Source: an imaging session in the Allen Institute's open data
# A motor cortex neuron that earned water in streaks and fell quiet between them

For a quarter of an hour, one neuron in a mouse's motor cortex controlled the animal's water supply. Its success rate jumped from 16% to over 90%, which looks like fast learning. But the experimenter had made the task easier, and the neuron did something less tidy than learn. It was rewarded 21 times in a row and faded while the rewards were still coming. It came back stronger, was rewarded 16 times in a row, and faded again. It stayed silent for the first 50 seconds of a final, hard run, then returned to earn ten more rewards.

In this session, success seems to have depended largely on the rules and on a passing state of the circuit, which carried over from one trial to the next. Several neighbours were tied to licking and drinking, and they hint at what that state may have been.

## The circuit and the task

Layer 2/3 of motor cortex is a network of interconnected neurons that combines input from sensory cortex, other frontal areas and the thalamus, and passes it to the deeper cells that command movement. A brain-computer interface gives one of these cells, the conditioned neuron, an artificial job: its activity moves something in the world. Nothing tells the brain which cell was chosen. It has to find out from the consequences.

Other work shows that mice can do this within minutes. Using the same kind of task, Daie and colleagues (2026, bioRxiv preprint) found that the conditioned neuron's activity rose about 2.2-fold over 40 trials, while most neighbours changed little. Local connections changed too, especially among cells active before the trial began.

Here a three-month-old female mouse sat with her head fixed while a two-photon microscope followed 29 hand-picked cells, 125 micrometres deep in primary motor cortex, near the top of layer 2/3. Her cortical neurons carried the red calcium indicator jRGECO1a, which brightens when a cell fires. She had also been injected to label noradrenaline axons, but the traces behave like separate cortical cells and are treated as such. Her earlier training is not recorded, and there is no record of pupil, eyes or body movement.

Each trial began with a tone and a water spout out of reach. Whenever the conditioned neuron's brightness passed a threshold, the spout stepped closer, and it stepped faster the brighter the cell became. The steps followed the cell by about 0.1 seconds. Eleven steps brought the spout into position, and a lick then released water. After one rewarded opening trial, four runs separated by short pauses gave 94 complete trials and 52 rewards.

Activity is given below as percent brightness above a cell's resting level, and differences as percentage points. All measurements come from this one session in one mouse.

## 1. The change of rule explains the leap in success

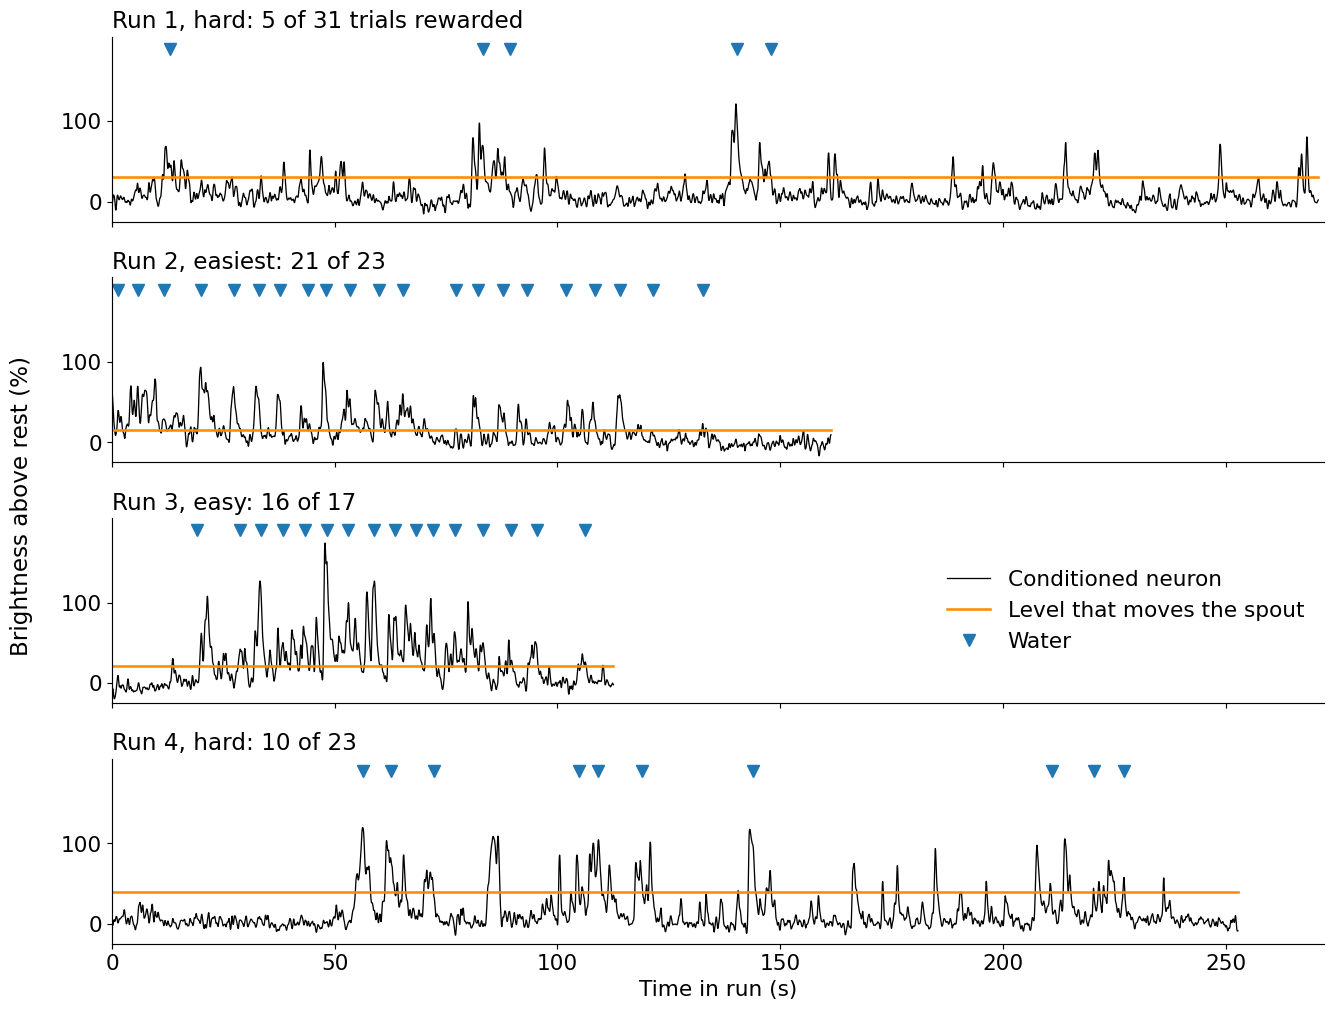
The figure shows the conditioned neuron's smoothed activity through all four runs. In the first, it had to exceed 31% to move the spout, and it had seven seconds to finish. It succeeded on 5 of 31 trials. The experimenter then lowered the threshold to 15%, roughly halved the rise needed for full speed, and allowed ten seconds. Success rose to 21 of 23 trials. With a threshold of 22% it was 16 of 17. With the threshold raised to 39% and the speed cut back, it fell to 10 of 23.

The cell did not have to change to produce that leap. Its activity from the first run, replayed through models of the spout with the second run's settings, would have won about 20 or more of 31 trials instead of 5. With the longer time limit it would have won nearly all of them.

The easiest threshold lay within the frame-to-frame noise of the measurement. On the last two trials of the second run the neuron showed no bursts, yet the spout made 8 and 10 of its 11 steps. Four earlier rewards in that run were won slowly, with smoothed activity never exceeding 28%. Noise that crosses the threshold moves the spout forward, and noise below it never moves the spout back, so even a resting cell slowly draws the water nearer.

## 2. The neuron surged, and faded while still being rewarded

The neuron did change. Its average activity over the four runs was 11%, 15%, 26% and 15%. For about 50 seconds in the middle of the third run it averaged 45%, and it often brought the spout in within about a second.

Few other cells joined in, but the conditioned neuron was not singled out. Measured against each cell's quietest moments, it gained 18 points from the first run to the third. Two cells active around drinking, which had become far more frequent, gained 23 and 9 points, and the median cell gained nothing. The conditioned neuron's resting brightness stayed within 4% across runs, so slow drift of the image is an unlikely cause.

The surprise is that the surges did not last. In the second run, activity in the two seconds after the tone fell from 31% on the first five rewarded trials to 8% on the last five. The decline ran across all 21 (rank correlation with trial order, −0.74). In the third run the cell sank from 45% to 6% in the closing 17 seconds, without a miss to discourage it. After a pause of 27 seconds, it averaged 3% over the first 50 seconds of the last run.

The cortex had not shut down during that silence. Two other cells spent 39% and 32% of it strongly active, compared with only 1–2% of the third run's surge. The circuit was busy with a different pattern.

Thirst explains part of the fading at most. The mouse licked about 17 times in the 2.5 seconds after each reward in the second run, and she kept this up while the neuron faded. Her licking dropped to about 9 licks late in the third run, and the session's last three rewards drew 6, 4 and 3. Growing satiety could therefore contribute to the second fade, but fits the first poorly. One guess for the first is that nearly free water removed the advantage of bursting.

A gain that comes and goes within a minute more probably reflects changing input to the cell than a lasting change in its synapses. Some gain may have lasted, though. After its silence the cell averaged 19%, and it fired 15 bursts above 75% in the last run, against 4 in the slightly longer first run.

## 3. A success carried over for one trial

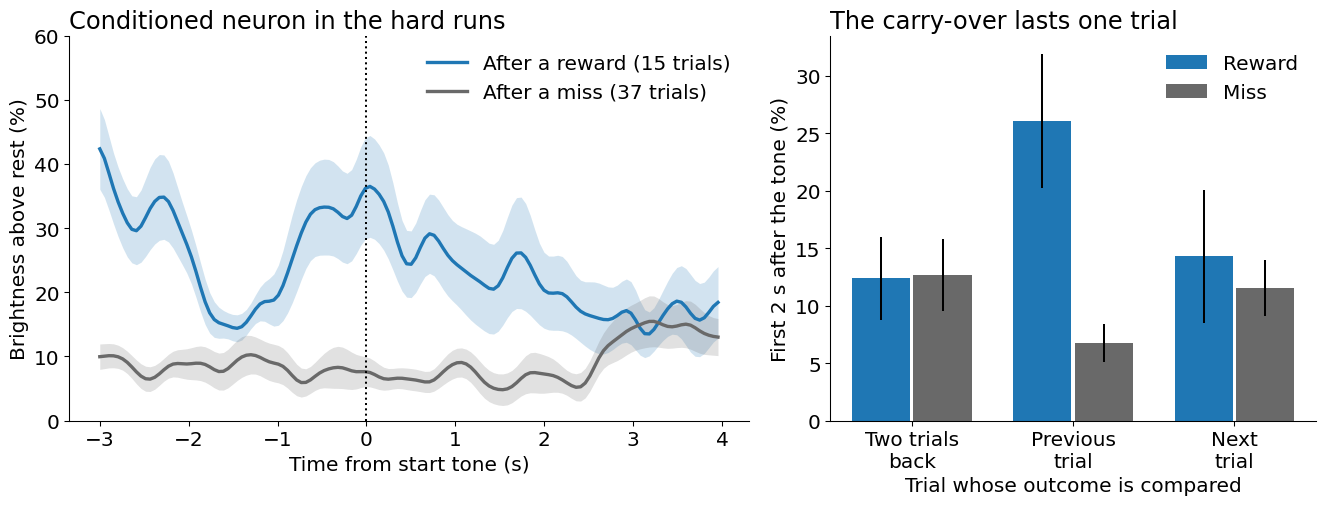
The two hard runs mixed rewards and misses, so they show how one trial bears on the next. Shading and error bars in the figures are standard errors. After a reward, the conditioned neuron averaged 26% in the first two seconds of the next trial. After a miss it averaged 7%. Shifting the sequence of outcomes against the activity gave so large a difference less than 1% of the time. The mouse won 8 of 15 trials that followed a reward, and only 7 of 37 that followed a miss.

The effect was brief. The outcome two trials back made no difference (12% against 13%), and activity did not foretell the outcome of the following trial either. A slow drift would have shown in both comparisons. Nor was the effect just the afterglow of the winning burst. After a reward, the rig waited for the cell to fall below threshold, which builds in the dip seen 1.5 seconds before the tone. The rise that follows is new activity.

The tone alone did little. Across all 39 trials that followed a miss, activity was 7% before it and 6% after. Within the second run's streak, activity rose from 13% to 22% across the tone, but the rig's wait for a quiet moment would by itself produce about four of those points. The tone or the spout's withdrawal may have triggered the rest.

It is tempting to conclude that water itself re-excites the cell that earned it. About 3.5 to 5.5 seconds after a rewarded burst, activity was near 30%, against 11% after an unrewarded one, and the gap survived allowing for burst size. Over four to nine seconds it was no longer reliable. But water also brought licking, a new trial and slight shifts of the brain. Allowing for those shifts cut the carry-over from 19 points to between 11 and 18, depending on how they were measured, and the smallest estimates were not reliable (p = 0.16).

One plausible mechanism is a bout of movement or alertness that lasts several seconds, drives this cell and outlives the reward. The next tone came only about three seconds after the water, soon enough to catch the same bout.

## 4. Eight cells marked successive moments of the reward

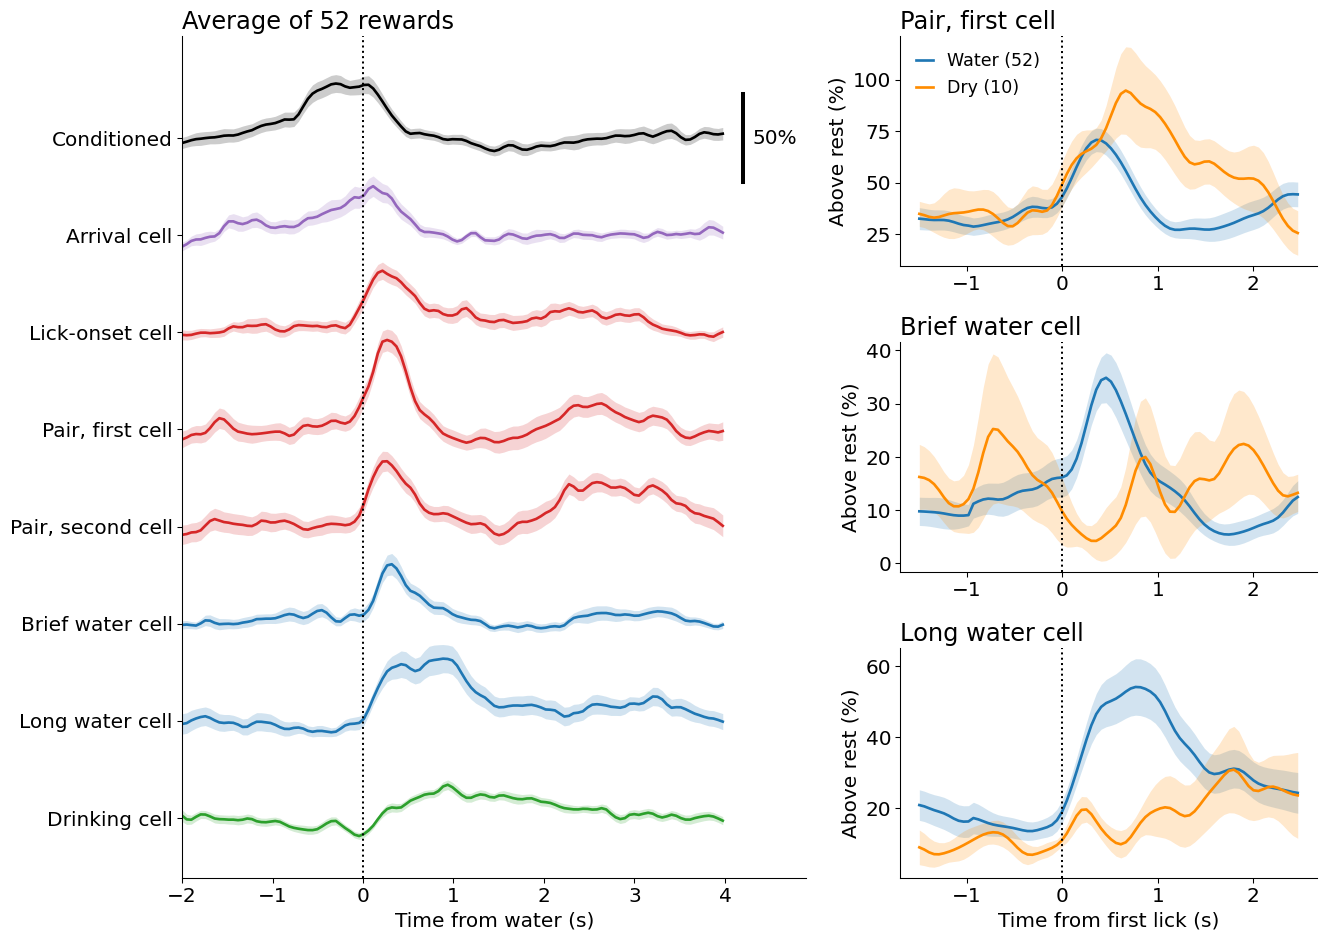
Eight of the 29 cells, or 28%, rose around the reward by at least 10 points more than they did at shuffled times. They did so in a consistent order, shown on the left.

The conditioned neuron came first, as the task requires. It reached 55% about 0.3 seconds before the water and had fallen halfway back 0.3 seconds after. An arrival cell built up as the spout came in and peaked at 0.1 seconds. Four cells then peaked almost together, between 0.2 and 0.3 seconds, each staying above half its height for only 0.5 to 0.7 seconds. Two slower cells peaked near 0.9 seconds. One of these, the drinking cell, stayed raised until about two seconds, through most of a bout of licking. Odd and even trials gave the same peak times to about 0.1 seconds for seven of the eight.

Most of these cells thus marked the change from waiting to drinking, and subsided while the tongue was still licking about seven times a second. The order probably follows a chain of events, with the spout approaching, the mouth opening, the tongue making contact and water arriving. It does not show that these cells excite one another. They also did much else: the timing of rewards predicted at most 19% of any neighbour's variation in held-out stretches of the session.

Seventeen more cells showed statistically detectable changes of under ten points, which should not be counted as reward signals. Even nearly silent cells dimmed by up to 9% as the spout arrived, probably because the image moved. Light from surrounding fibres can add changes of similar size.

## 5. Dry licks separated licking from water

On ten occasions the mouse licked the spout before it was fully in position and got nothing. These accidents, shown on the right of the figure above, separate the act from its result.

Three of the four cells that peaked together were about as active without water as with it. In the first 0.7 seconds they reached 77%, 55% and 57% on dry bouts, against 66%, 62% and 38% on rewarded bouts. They probably carry a command to begin licking, or sensory feedback from the mouth. The arrival cell did not need water either.

Two cells were different. A brief water cell reached 30% with water and 5% without (p = 0.002). A long water cell reached 45% with water and 15% without (p = 0.02). Cells that look alike in an average around reward can therefore be driven by different things.

The evidence is modest. Dry bouts were few and short, and most came in the first run, although both differences held within that run. The two water cells could be responding to the click of the valve, to liquid on the tongue or to swallowing, and need not represent the value of the reward.

## 6. A water cell was most active at rewards that followed a failure

The brief water cell was about three times as active when the previous trial had been a miss. It averaged 67% just after those 8 rewards, against 21% after the 43 that continued a streak. The difference survived correction for having examined 29 cells, and was borderline within the hard runs alone (56% against 22%, p about 0.05). Part of it preceded the water: in the second beforehand, the cell was already at 28% against 10%. The further rise at the water was larger too, but not reliably so (p = 0.23).

The cell was not alone. The lick-onset cell, which needed no water, also doubled its activity at these rewards (64% against 31%), and several others leaned the same way. The two cells with the largest licking responses showed no such preference: 51% against 62% in one, and 54% against 61% in the other.

A larger response to less expected water resembles the prediction error known from dopamine neurons. But this difference began before the water and was shared with a licking cell, and the water cell also fired large bursts with no water present. More probably the mouse was more aroused, or moved more vigorously, when the spout ended a dry spell. The cell's input may also adapt when rewards come every few seconds.

## 7. A tightly coupled pair also fired when the spout was untouched

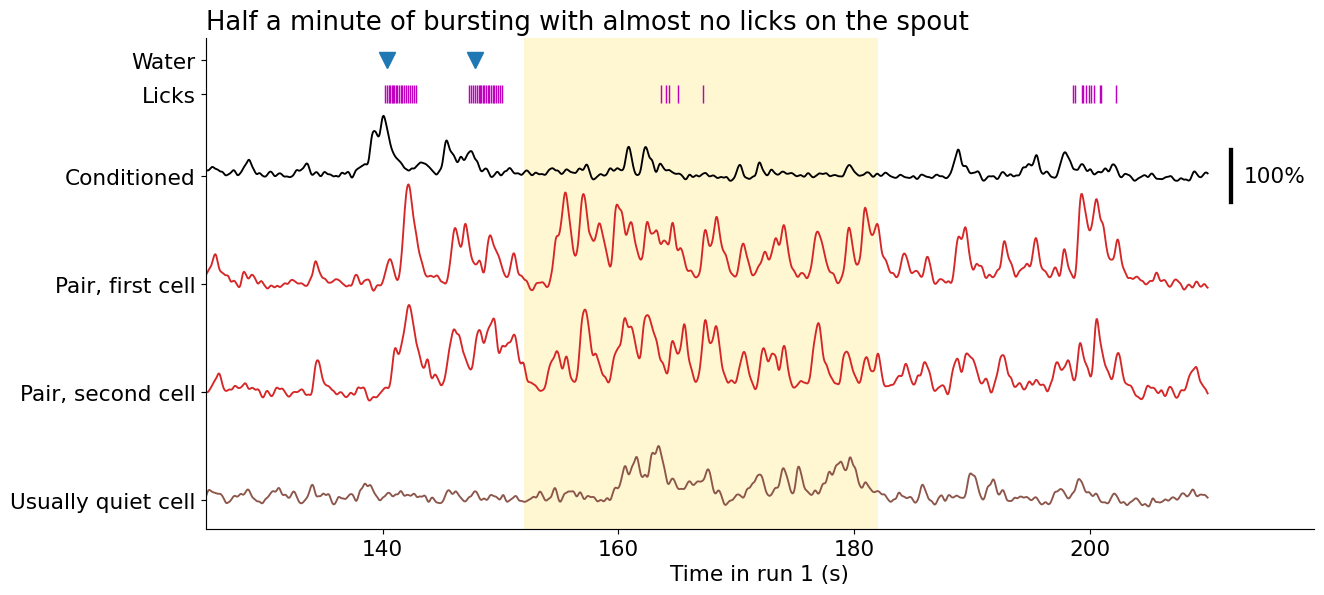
Two of the licking cells were the most closely coupled in the sample. Their activity correlated at 0.67, whereas the median pair correlated at 0.08. Their frame-to-frame noise was almost unrelated (0.03), so they were not one patch of tissue measured twice.

During long drinks they fired in two waves. One cell went from 75% at the start to 27% in mid-drink and back to 50% roughly 2.5 seconds after the water. The other went from 64% to 36% to 65%. The second wave was largely missing after short bouts. It could mark the drop running out, or be a stop signal, as cerebellar Purkinje cells ramp before both ends of a licking bout (Gaffield and colleagues, 2022, eLife). This session cannot decide. Lick recording paused between trials, usually about 2.3 seconds after the water, and 26 of 40 long drinks were still under way when it did.

About a quarter of the pair's large bursts came more than two seconds from any recorded lick. In the shaded half-minute of the figure, which followed two rewards, each cell burst about every 2.5 seconds. They averaged 68% and 63%, three times their earlier level. The tongue touched the spout only five times, but the spout was out of reach for over four-fifths of that period. A usually quiet cell joined them and spent two-thirds of all its strongly active time in this one episode. The conditioned neuron averaged only 8%, and no water was earned.

The pair's activity also correlated with small sideways displacements of the brain, at about 0.4 overall and 0.3 away from licking. Displacement is unlikely to have created the signals. It was nearly always under a micrometre, it barely affected quiet cells, and the bursts rose fast and fell slowly, as calcium signals do. More probably the mouse was moving her mouth or licking the air, which the spout cannot sense. Signals related to movement are widespread in the mouse brain and strong in motor regions (Wang and colleagues, 2025, Nature Neuroscience).

## What this suggests about the circuit

The conditioned neuron's closest partners were these same two cells, with correlations of 0.38 and 0.33, or 0.24 and 0.15 once their shared timing around rewards was removed. One of them was also the cell that gained most during the surge. A reasonable guess is that the conditioned neuron shared input with a group of cells serving movements of the mouth, and that the mouse drove it by falling into a bout of such behaviour. Drinking would then tend to renew the conditions for the next reward, producing streaks. The link was loose. The pair could burst for half a minute with little effect on the conditioned neuron, and it stayed active through the first fade, while the long water cell faded both times.

Without video or direct stimulation of the cells, that account remains a guess. The firmer result is that a cortical neuron can show a large rise in activity under reward, lose it within a minute and later burst again. Here, 21 easy rewards in a row were not enough to keep it firing.

